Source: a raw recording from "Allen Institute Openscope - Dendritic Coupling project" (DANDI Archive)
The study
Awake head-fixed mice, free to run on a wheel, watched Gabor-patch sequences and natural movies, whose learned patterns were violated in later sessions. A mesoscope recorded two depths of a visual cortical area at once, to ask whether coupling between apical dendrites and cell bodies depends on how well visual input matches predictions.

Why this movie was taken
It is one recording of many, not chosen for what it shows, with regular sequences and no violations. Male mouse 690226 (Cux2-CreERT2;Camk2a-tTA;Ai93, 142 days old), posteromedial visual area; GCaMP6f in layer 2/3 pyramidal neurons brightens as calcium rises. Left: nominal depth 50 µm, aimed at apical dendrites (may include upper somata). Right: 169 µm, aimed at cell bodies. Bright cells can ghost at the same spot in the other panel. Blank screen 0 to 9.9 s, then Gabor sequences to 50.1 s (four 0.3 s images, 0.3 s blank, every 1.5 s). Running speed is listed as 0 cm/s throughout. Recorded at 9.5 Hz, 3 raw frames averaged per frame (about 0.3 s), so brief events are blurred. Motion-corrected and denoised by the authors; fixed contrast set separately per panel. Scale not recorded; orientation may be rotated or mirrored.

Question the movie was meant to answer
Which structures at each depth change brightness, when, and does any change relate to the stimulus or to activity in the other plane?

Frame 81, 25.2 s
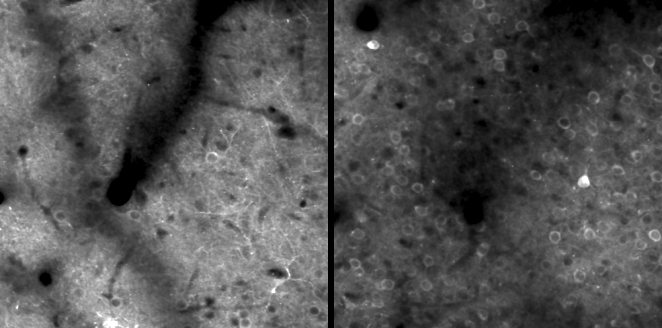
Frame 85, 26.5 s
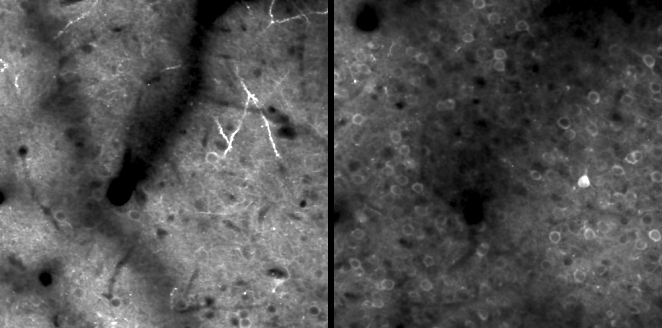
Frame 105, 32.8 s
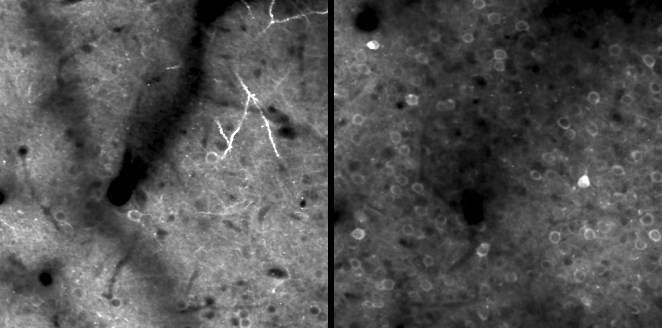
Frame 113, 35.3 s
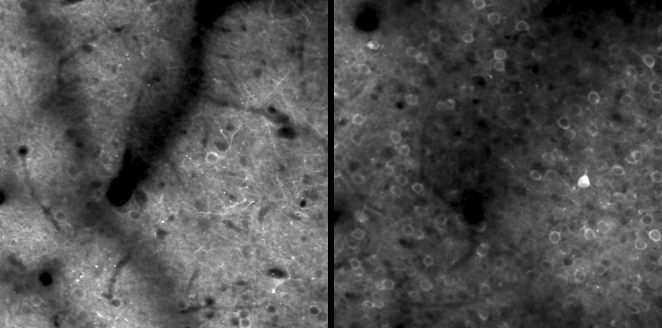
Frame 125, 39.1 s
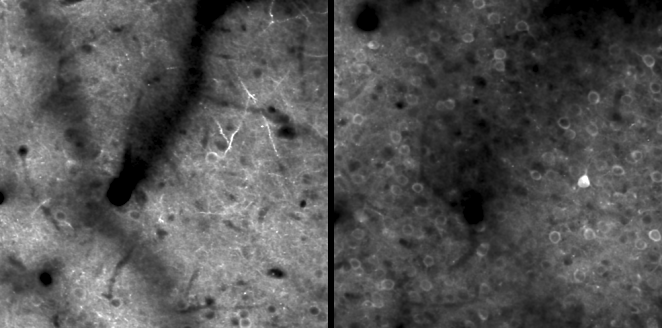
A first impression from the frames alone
Tree-wide dendritic events begin at sequence onset, early enough that anticipation competes with a visual response. Seen: six strong events (about 20.5, 26.5, 29.3, 30.9, 32.5 and 38.4 s) all rise within about 0.1 s of a 1.5 s-grid onset. Several are already intense in the frame that starts at onset, and the 29.3 s one may begin slightly before it. The neuropil peaks only 0.6 to 0.9 s after onset. Known: visual latency plus GCaMP6f rise time leaves little room for such an early full-tree rise. Inference: the cell responds to the first image very quickly, or its dendrites are driven by a learned expectation of the 1.5 s rhythm. Spontaneous firing on the blank screen shows the events do not need a stimulus.

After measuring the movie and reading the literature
Dendritic flashes cluster at picture onset; anticipation untested
In a mouse visual area, all 9 strong flashes of one nerve cell's branches during picture sequences on two days began close to the moment a sequence started, but it answered only 6 of 27 starts on the main day, and the timing is too coarse to tell a quick reaction from a prediction.

What cannot be tested comes first. These clips hold no omitted, delayed or jittered images, onset times are rounded to 0.1 s, and the traces are denoised and averaged in threes. A fast reaction and an expectation that peaks at onset would look the same.

What is seen: one spiny arbor in the shallow plane of area PM, with its outlying segments, brightens as a unit. All 6 strong events during the Gabor block fit a start 0.04 to 0.15 s after a sequence onset. The same arbor, imaged 17 days earlier while the mouse ran, gave 3 strong events in its block, again all near onset. Nine of nine on two days is unlikely by chance, although the arbor was chosen after viewing and a weak, unlocked event was left out.

The lock is not a strong drive. On the main day 21 of 27 onsets drew no strong event, the first onset after the blank drew none, and the cell was no less active on the blank screen. The stimulus appears to time its bursts rather than add to them.

The first reader's impression of extreme earliness has a plain cause. Each frame averages raw samples spanning 0.3 s, so an event starting at +0.1 s already looks strong in the frame labelled as onset. The 29.3 s event needs only its last raw sample, at +0.12 s. Four of six events disfavour a start 0.1 s before onset; the other two do not discriminate, and none separates 0.00 from 0.10 s.

Some measurements go the other way. On day 125 one event has a small foot in every piece of the arbor, in a frame whose last raw sample is at onset; neighbour-based denoising could produce that, but it was not shown to. A second left-plane structure rises before onset in four events, and a deep cell does so about 0.27 s before. These follow the start of the gray screen, so a late reply to the sequence's end is a live rival for the arbor too. Strong transients elsewhere after the first, unpredicted onset came at +0.29 s or later.

The nearest paper opened, in PM layer 2/3, argues that ramping under regular stimulation is not prediction (PMC13496207); a V1 sequence study finds pre-sequence ramps before training (PMC10849505). No paper on this dataset was found.

Conclusion, for this one arbor in one mouse: events cluster at sequence onset. An unreliable visual onset response is most likely (about 65%, inferred), a late reply to the gray screen next (15%), anticipation possible (10%). Raw session traces and altered timing would decide.

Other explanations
1. RESPONSE TO THE PRECEDING GRAY SCREEN OR LAST IMAGE (about 15%). Gray starts 0.3 s before onset, so a 0.4 s delay looks identical. For: structure y61 x16 fits at -0.16 to -0.04 s, i.e. 0.14 to 0.26 s after gray onset, and a deep cell fits just after gray onset (about -0.27 s), so other structures seem timed by the end of the sequence. Against: small jitter for so late a response.
2. LEARNED ANTICIPATION (about 10%). For: tight phase on two days; foot in frame 60 of rec_15985499 in 4 of 4 pieces, 11 to 17% of peak, so it is not the separate shaft crossing there; early structure y61 x16. Against: no main-movie event needs pre-onset calcium. Onset times are rounded to 0.1 s and one raw frame is 0.105 s, so the foot is within error.
3. CHANCE OR SELECTION (about 5%). For: one arbor chosen after viewing among dozens of components; weak event excluded. Against: 9 of 9, with 3 from another day.
4. PROCESSING (explains the earliness; about 5% for any larger role). Averaging three raw frames makes a +0.1 s event look intense in the frame starting at onset. Simulated neighbour interpolation moves a fitted onset earlier by up to 0.09 s and would give a foot like that in frame 60 (inference). Neither can create a phase lock across the 1.5 s cycle.

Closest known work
NEAREST OPENED: PMC13496207 (passages). Same area (PM), layer 2/3, passive regular stimuli; concludes that ramping reflects intrinsic timing and recovery from the last stimulus, not prediction. Differs: somatic populations, GCaMP8f, audio-visual stimuli, random-interval controls. Left as new: only the single-arbor, two-day example of sequence-onset timing.
PMC10849505 (passages): V1 layer 2/3, trained ABCD sequences; pre-sequence ramp present at baseline, training favours stimulus-locked responses. Differs: V1, not a dendritic tree.
PMC10860604 (passages): A-B-C-D-gray Gabor sequences in somata and apical dendrites over days. Differs: violation responses, averages.
PMC10192216 (passages): population transients at gray-to-Gabor transitions.
PMC6974354 (passages): tuft-wide calcium dominates apical tufts. Differs: layer 5 of V1.
PMC7043888 (passages): pre-stimulus ramping common in VIP cells, rare in excitatory cells. Differs: task.
PMC9450563 (search abstract only, a check, not opened): 50-100 ms visual delay.

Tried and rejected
Frame start as event time (frames span 0.3 s). Clipped core pixels for timing. Neuropil peak as a latency standard (slow sum). My first account of the day-125 foot as contamination by a crossing shaft: rejected, since it is in all 4 pieces, including ones away from the shaft. Global locking: non-arbor events occur at all phases, though neuropil means in this mouse do follow the 1.5 s cycle, with peaks at different phases on the two days (0.58 and 0.98 s). Parent soma: strongest right-plane matches are at the arbor's own position, likely crosstalk; a deep patch near y265 x84 (r 0.73) was not followed up. Denoising and PM-latency references could not be opened. Two blank-screen events lie 0.12 and 0.15 s before an extrapolated grid: too few to use.

